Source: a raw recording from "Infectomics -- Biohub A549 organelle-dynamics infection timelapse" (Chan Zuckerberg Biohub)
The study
Live A549 human lung adenocarcinoma cells carrying fluorescent reporters were filmed in 3D on Mantis, a combined label-free and light-sheet microscope, in three conditions: uninfected, dengue virus at MOI 5, and Zika virus at MOI 5. Each has 81 fields from one well; fields of one well can overlap and are not independent replicates.

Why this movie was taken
It is one dengue field (well B3) of a systematic collection on organelle dynamics during infection, not chosen for what it shows, and may be uneventful. Left panel: fluorescence, green = CAAX-mScarlet (plasma membrane), magenta = H2B-IFP (nucleus). Right panel: label-free phase of the same field, one plane. No channel reports which cells are infected. There are 11 frames, 120 min apart, from 5 to 25 h after infection (taking the archive's 'hours post perturbation' as the first frame); 0.260 µm per pixel. Fluorescence is a projection that may not span the cells' whole depth, at gamma 0.7 with fixed contrast; the brightest parts can saturate. Bleaching, drift and focus were not corrected.

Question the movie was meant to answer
What, if anything, changes in the membranes, nuclei and overall form of cells in a dengue-exposed well over this period, and does it differ from uninfected or Zika-exposed wells?

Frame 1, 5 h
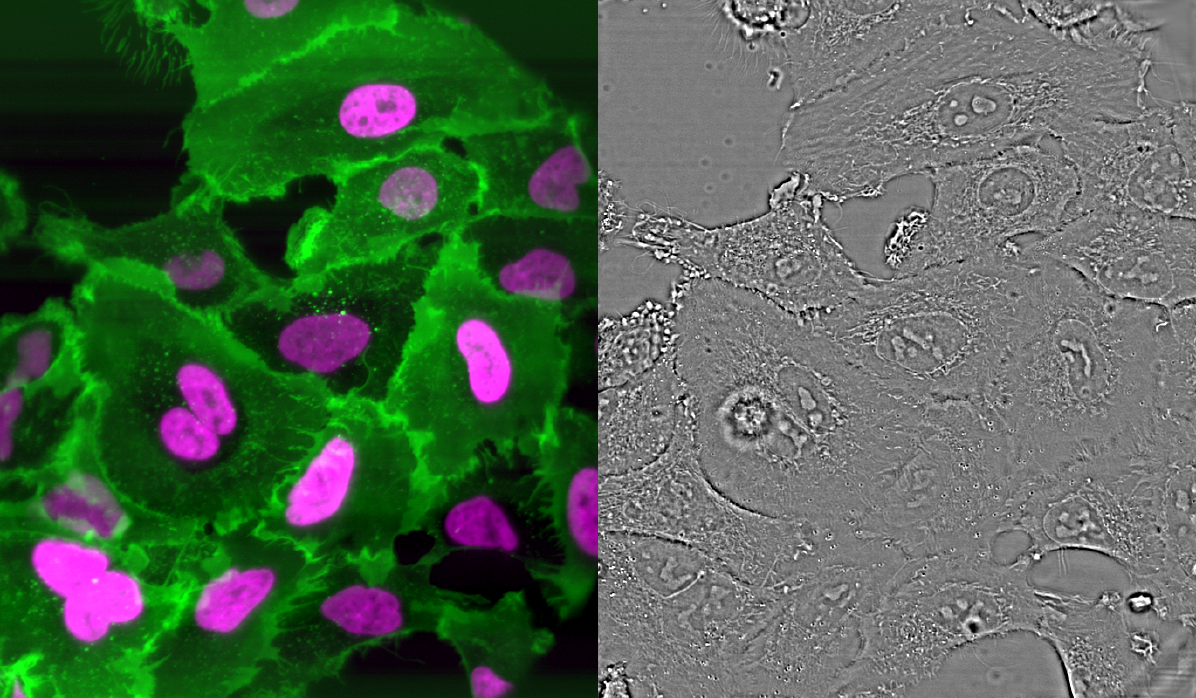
These A549 cells, an epithelial line from lung adenocarcinoma, form a spread, still incomplete sheet, and dengue virus has had about 5 h to enter them. CAAX-mScarlet is held in the inner leaflet of the plasma membrane by a lipid anchor, so it outlines ruffles, overlapping margins and the fine spikes bordering open substrate; the small puncta near several nuclei are probably endosomes carrying internalised membrane. H2B-IFP is built into chromatin and reports nuclear shape and compaction. Phase adds bright nucleoli and granular, thread-like cytoplasm around the nuclei, probably including mitochondria.

In other work, dengue enters by endocytosis, fuses from acidified endosomes and replicates on remodelled ER membranes; a live reporter of its protease first responded about 8 h after infection and was half-maximal near 14 h [PMC9640912]. Neither reporter here marks the ER or virus, so this field can show only downstream effects on cell form, adhesion, division or survival.

For now the cells look healthy: they are flat and attached, with smooth interphase nuclei and no clear mitotic figures or widespread blebbing. One large central cell appears to hold two closely apposed nuclei, and a round, haloed body about 15 µm across rests over one of them. Nearby, an H2B-saturated, lobed profile is resolved by phase into two closely packed nuclei, possibly another binucleate cell or two touching neighbours. Failed cytokinesis could explain paired nuclei, and nothing about them indicates infection.

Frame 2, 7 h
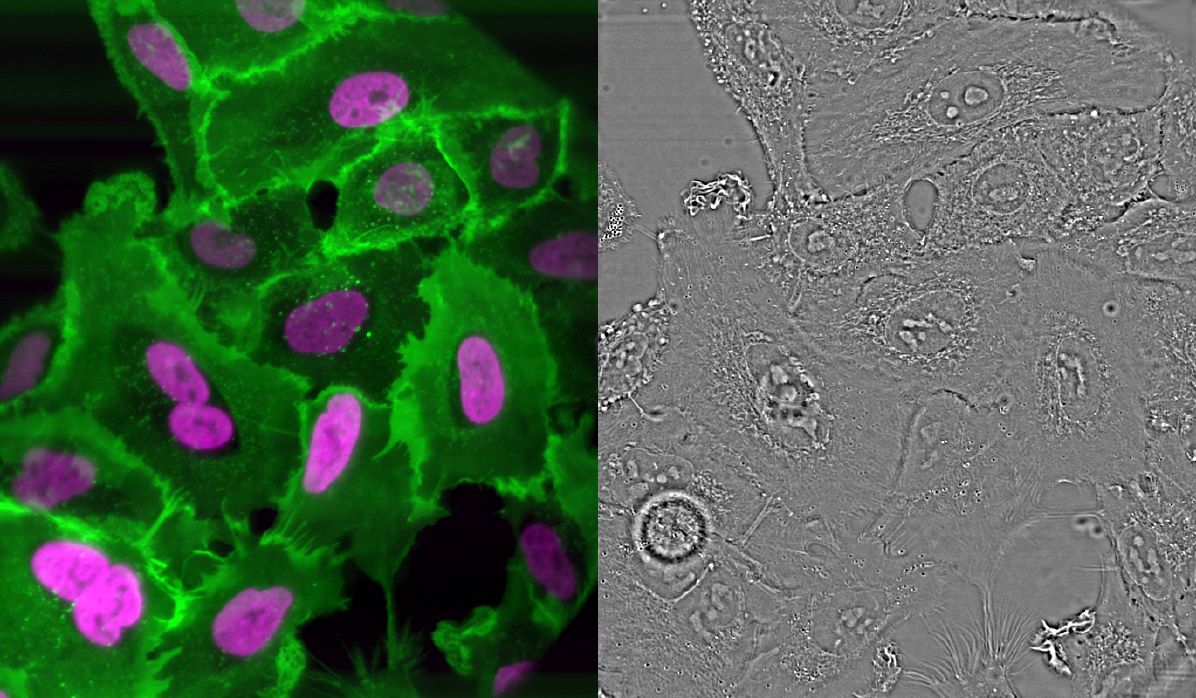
The sheet is rearranging through migration, closing one gap while opening another. Near the upper cells, spreading margins reduce a broad bare area to a small hole, and an elongated cell now occupies the upper-left edge. In the lower right, cells have parted. One nucleus has shifted outward, another is no longer in its earlier place, and the central cell's lower edge tapers to a stalk above a fan of fine fibres. These are probably retraction fibres, membrane-covered strands still held by adhesions as actomyosin pulls a cell body away, so this looks like normal traction rather than lysis.

The paired central nuclei have turned from side by side to end to end but remain together, which supports one binucleate cell. A round, haloed body at lower left, roughly 18 µm across, has no matching condensed H2B signal. It could be a loose cell resting on top or a mitotic cell whose chromosomes lie above the projected depth; this frame cannot separate them. H2B has dimmed generally, but nuclei in uninfected fields lose as much over the same interval, so this is probably bleaching. Nuclei remain smooth and nucleoli distinct, with no recognisable dengue effect.

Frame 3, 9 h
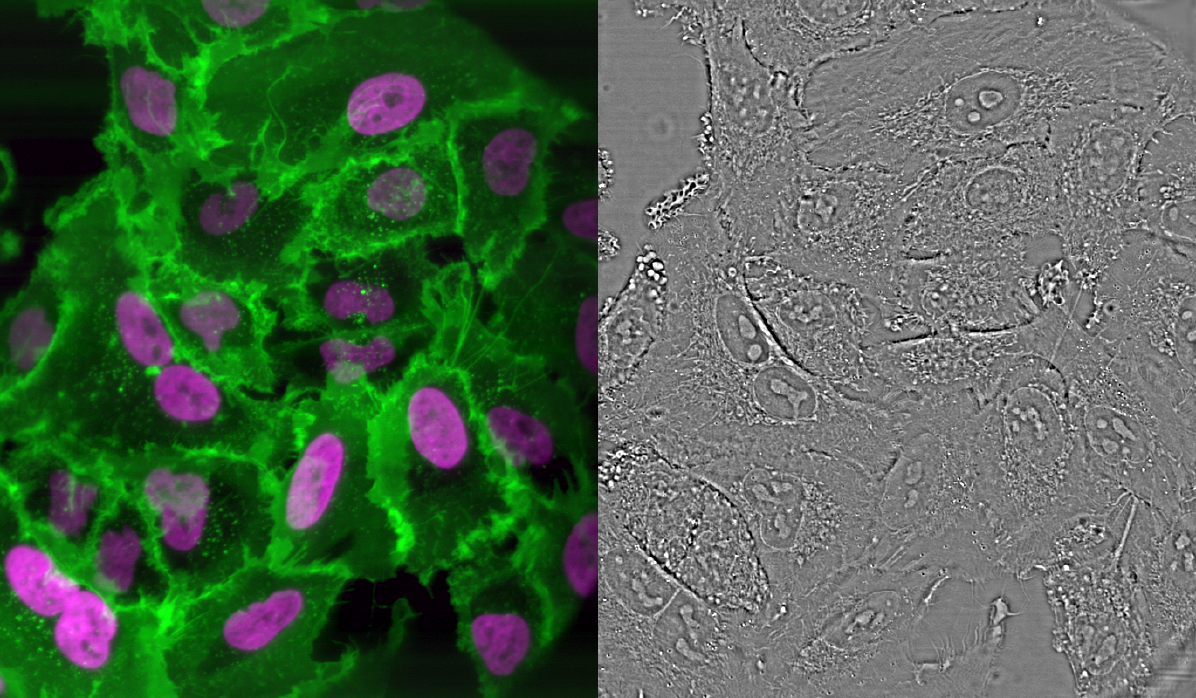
The central cell with the single nucleus has probably divided between frames. Two smaller H2B nuclei, about 160 and 173 µm² against roughly 286 µm² before, lie parallel where it was, facing each other across a new CAAX and phase boundary, with internalised puncta clustered beside and between them. The pair carries nearly equal H2B signal, as sisters should, and together about as much as the mother. The narrow gaps around them fit a mother that rounded, loosened from its neighbours and left daughters still respreading. Mitosis itself fell within the 2 h interval.

At lower left the haloed body is gone, and two small nuclei with matched, dim H2B lie together in thick, granular cytoplasm. They are probably sisters too, and the body seen at 7 h may have been their rounded mother.

A granular cell with its own indented nucleus now lies against the binucleate cell, where no nucleus showed at 7 h. It probably crawled in or settled from above, although its source is not visible. The neighbour whose nucleus lay at lower left has moved inward by about 30 µm, its nucleus also indented, probably by crowding or overlap.

Cells have spread into much of the lower-right gap, and the fibre fan has disappeared. The binucleate pair has separated slightly. Cells here can still divide and migrate, but whether these particular cells are infected is unknown.

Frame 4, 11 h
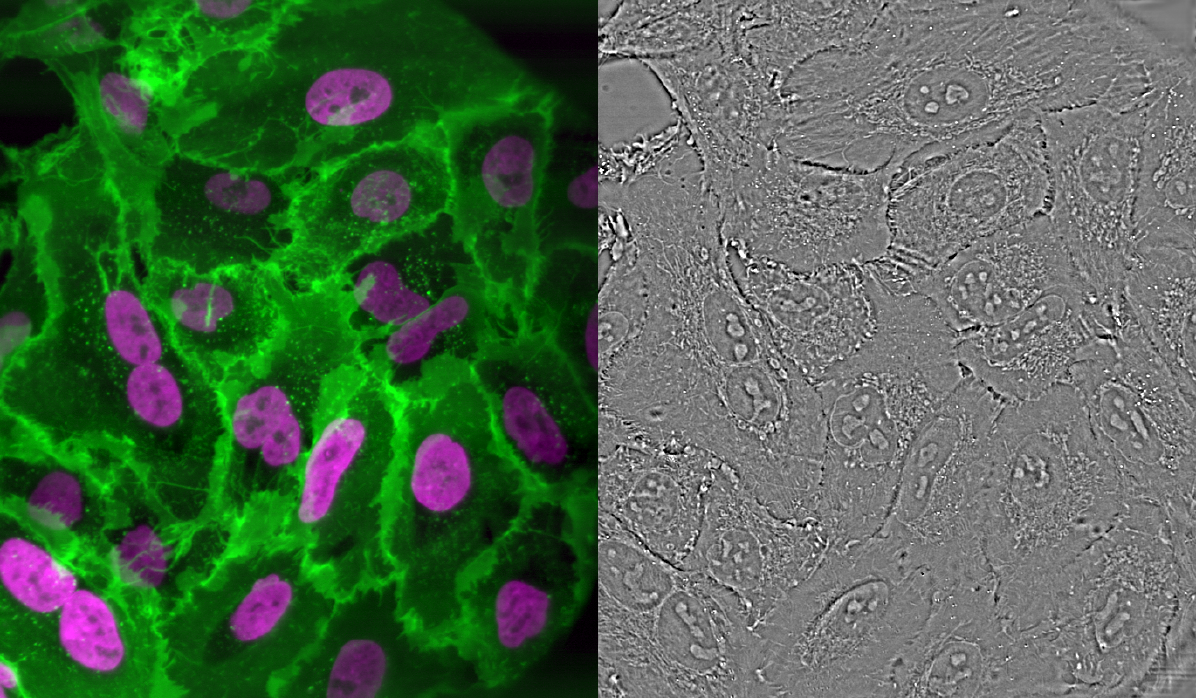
The sheet is closing its gaps as cells spread and migrate. The cell with the indented nucleus, left of centre, has moved up and inward; it now extends a broad, smooth lamella toward the new daughters, while fine strands behind it are probably retraction fibres. Neighbours cover the lower-right gap, where another nucleus has entered from below.

Both presumed daughter pairs now support the division reading. The central two have larger nuclei with several clear nucleoli, a CAAX boundary still between them, and have flattened and turned together. The lower-left two have moved apart and thinned, so the thick, granular cytoplasm seen at 9 h was probably incomplete respreading.

The binucleate cell's nuclei touch again, so their slight separation was not a lasting change. The migrating cell's nucleus remains deeply lobed, and a CAAX line crosses another notched nucleus, possibly a membrane fold pressing on it. Around 11 h, no rounding or blebbing suggests virus-induced injury, though infection could still be progressing invisibly.

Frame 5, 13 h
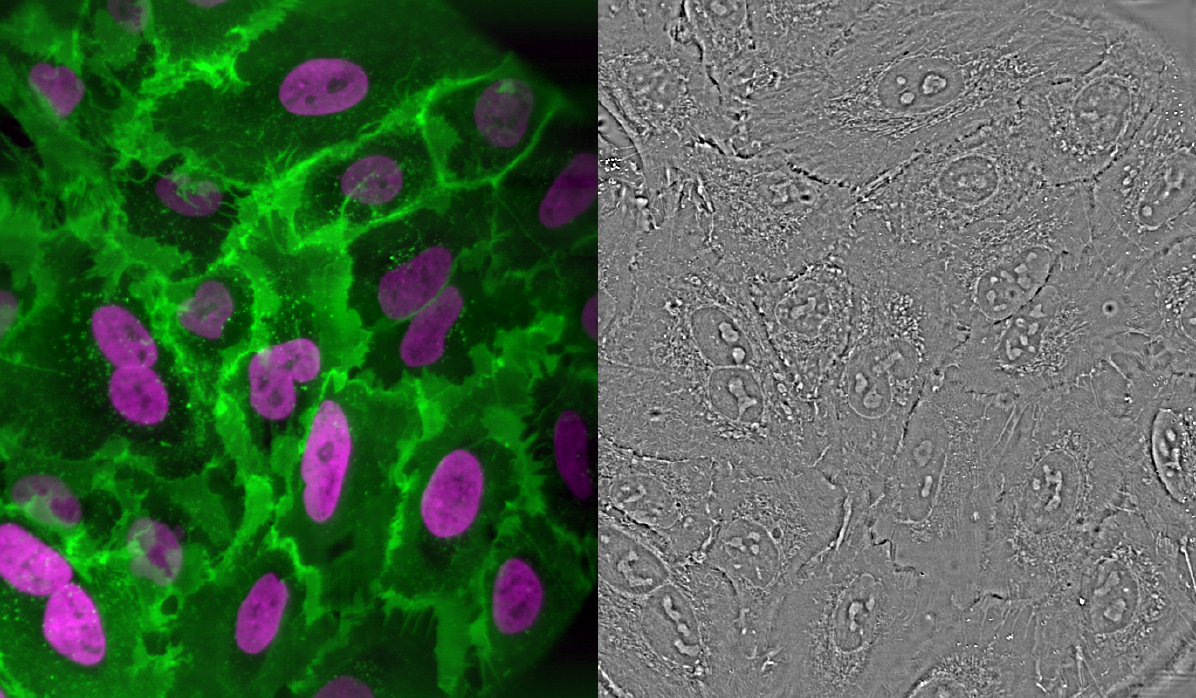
The cells are still closing the sheet, now largely by extending over one another. At upper left, the nucleus nearest the bare area has apparently moved outward, and spreading membrane leaves only a narrow gap. Several thin CAAX borders have become broad, serrated bands, probably overlapping lamellae whose stacked membranes add their signal.

Nuclear shape is responding locally. The migrating cell's lobed nucleus has bent into a deep hook but keeps a smooth outline and clear nucleoli, which fits mechanical deformation or an inherited irregular shape better than apoptotic fragmentation. Phase shows a granule cluster beside it where CAAX puncta gather, possibly endosomes or lysosomes. Just below, a narrow, bar-like nucleus has broadened, probably as squeezing eased. The CAAX line over the notched nucleus has gone while the notch persists, so that fold alone does not explain it.

The central daughters remain adjacent, and the binucleate cell is intact. I see no mitosis, death or change attributable to dengue.

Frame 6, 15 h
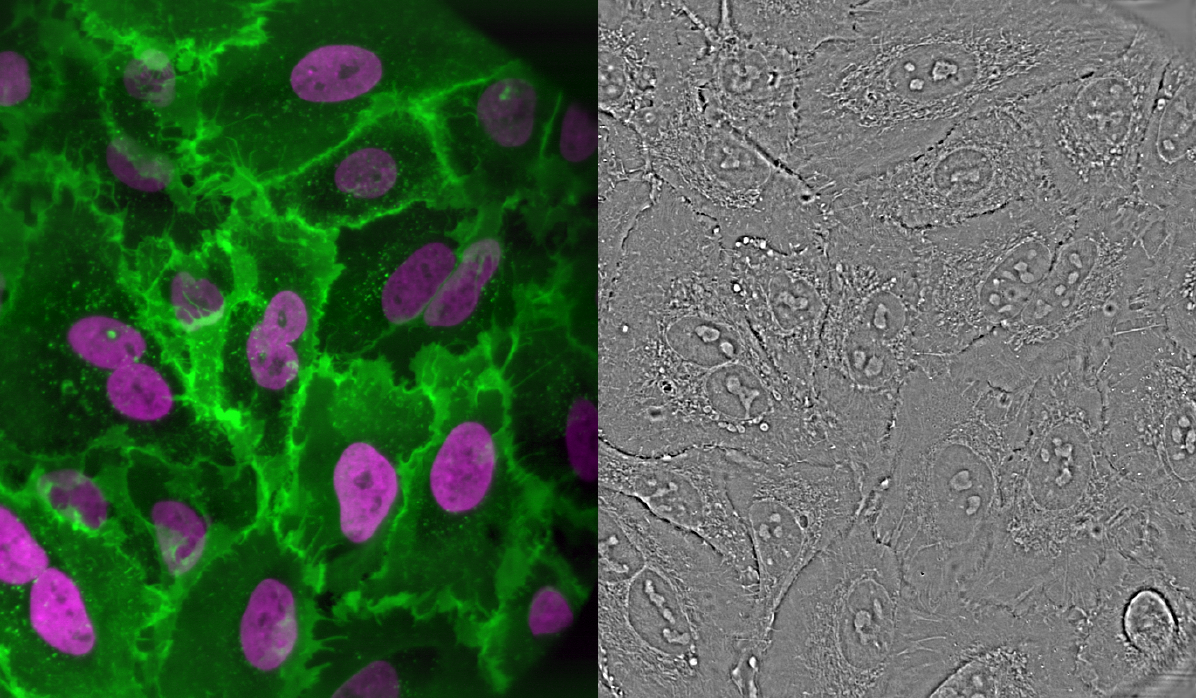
The sheet closes further as lamellae override neighbours. The upper-left gap is largely covered, and CAAX patches, some with finger-like edges, now cap several nuclei, probably protrusions crossing over or under them.

A cell at the lower right edge has apparently thickened. Phase shows a sharply rimmed oval about 14 by 15 µm where a flatter, nucleolated nucleus about 20 µm long lay at 13 h. Its H2B area is smaller but no brighter, and the edge of the illuminated region cuts part of it off, so chromatin condensation is not shown. Another right-edge cell had a similar rim at 13 h, kept its nucleoli and has since flattened, which makes transient rounding or crowding as likely as mitotic entry or early death. No chromosome plate, fragmentation or blebbing is visible.

The hooked nucleus has straightened into stacked lobes still joined at a notch, while the bar-like one below has widened into a teardrop. Both keep smooth outlines, supporting reversible deformation as crowding shifts. The central daughters now lie side by side, with a faint CAAX line still between them.

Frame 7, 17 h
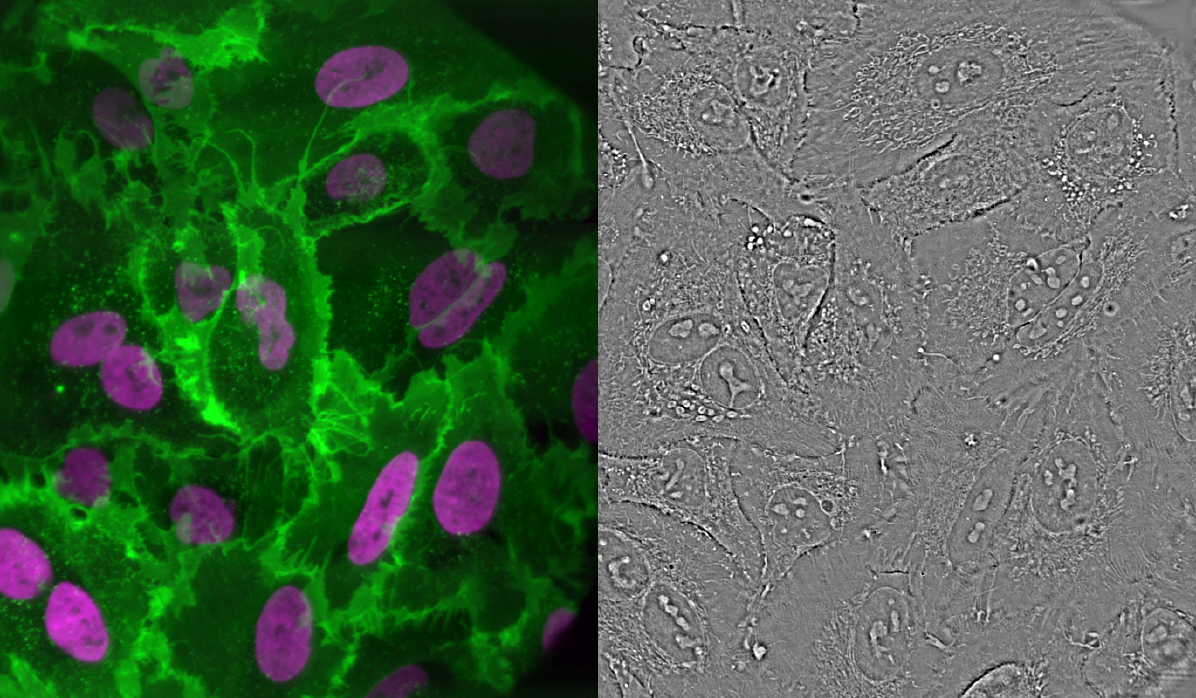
The cell that thickened at the lower right edge now looks flatter, with a rounded, nucleolated nucleus in granular cytoplasm instead of a sharply rimmed body. That argues against early death and favours a transient contraction; mitotic exit remains possible, but no second nucleus is visible. Its H2B is cut off by the edge of the illuminated region, so only phase shows the whole nucleus.

In the lower centre, a neighbouring cell's oval nucleus has narrowed into a smooth, slanted ellipse, probably because actomyosin tension or crowding is elongating the cell. Its lamella has partly withdrawn, and a fan of CAAX strands lies where the membrane had spread, probably retraction fibres. The notched, lobed nucleus has lengthened but remains joined, while the central daughters are pressed so closely that phase nucleoli and a CAAX line distinguish them better than H2B.

Perinuclear granules look more refractile in some cells, especially at upper right, and also beside the binucleate nuclei and in the granular cell next to them. They could be lipid droplets or lysosomes, but focus may contribute, and they cannot be attributed to dengue.

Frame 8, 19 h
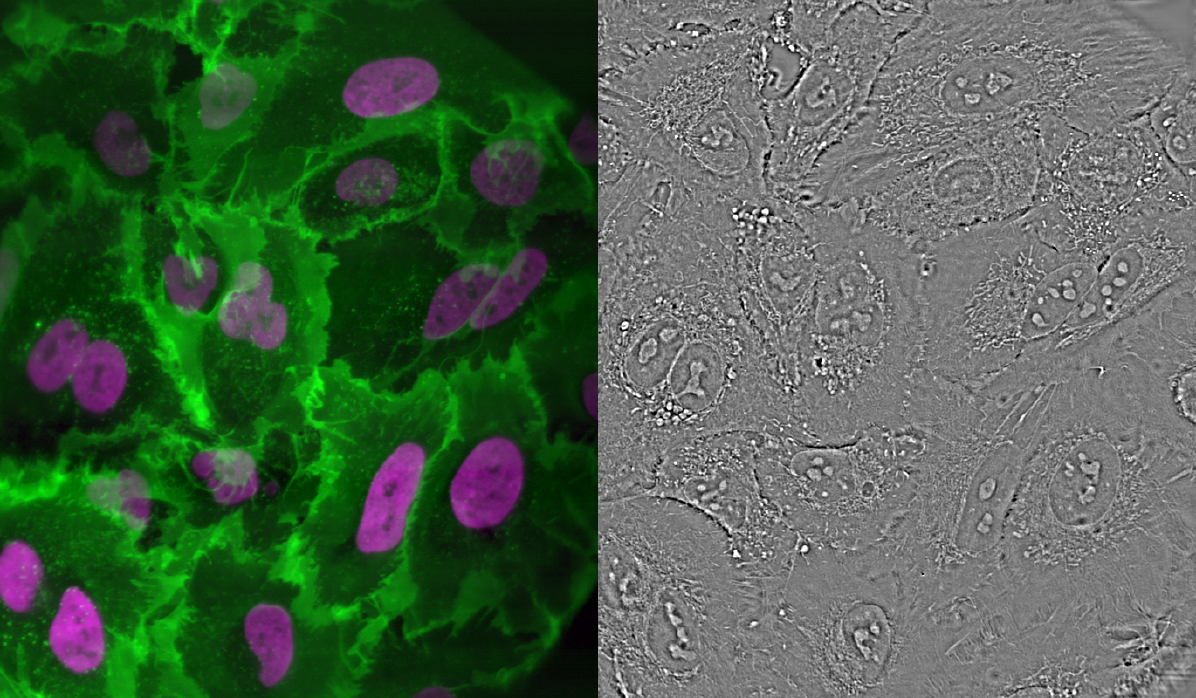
The lower-left cells are being mechanically deformed as neighbours move over or under them. One small nucleus has shifted up and become scalloped, with CAAX ridges fanning across it, probably membrane folds or overlying protrusions indenting the envelope. Its nucleoli persist in phase and it has not condensed, which argues against apoptosis. A small H2B body beside it, about 8 µm² and perhaps the faint bulge on its edge at 17 h, is probably a micronucleus. This nucleus tracks back to one of the probable lower-left daughters, so a lagging chromosome could explain it; such errors are common in cancer lines and do not point to dengue.

The lobed nucleus has folded from a stack into a compact cluster, and the lowest central nucleus has become bean-shaped, both still smooth. The binucleate pair has rotated side by side, and more refractile granules now surround it, so that cell's vesicle or droplet load has grown while its nuclei stay intact. At upper right the granules are about as numerous as at 17 h, though somewhat less bright, a difference focus could make. The central daughters have slid apart lengthwise. A cell near the upper-left gap has moved inward, leaving a small opening.

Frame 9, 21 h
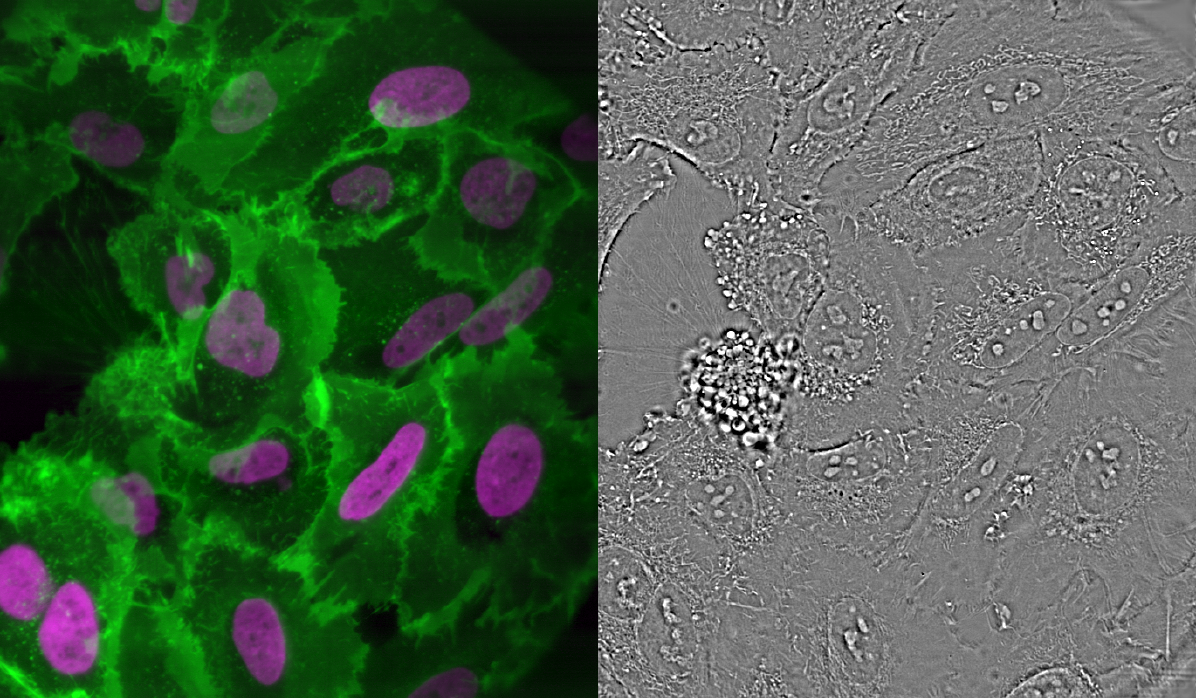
The binucleate cell at left has collapsed, probably by apoptosis, the first likely death in this field. At 19 h it was spread, with two smooth, nucleolated nuclei. Now both H2B nuclei are missing from its territory, and phase shows a heap of refractile spheres at the inner edge of newly exposed substrate. CAAX forms a mesh over the heap, probably the crowded outlines of blebs, and fine radial strands across the gap look like retraction fibres. Actomyosin contraction probably pulled the cell in and drove blebbing. Its chromatin may be dispersed or above the projected depth, so an abnormal, blebbing mitosis is not excluded. Dengue can kill A549 cells in other work, but one abnormal binucleate cell cannot establish that here.

Neighbours survive. The scalloped nucleus has smoothed into a bean, supporting reversible membrane indentation, with a faint micronucleus still beside it. The lobed nucleus has broadened into one notched body, probably as local forces shifted.

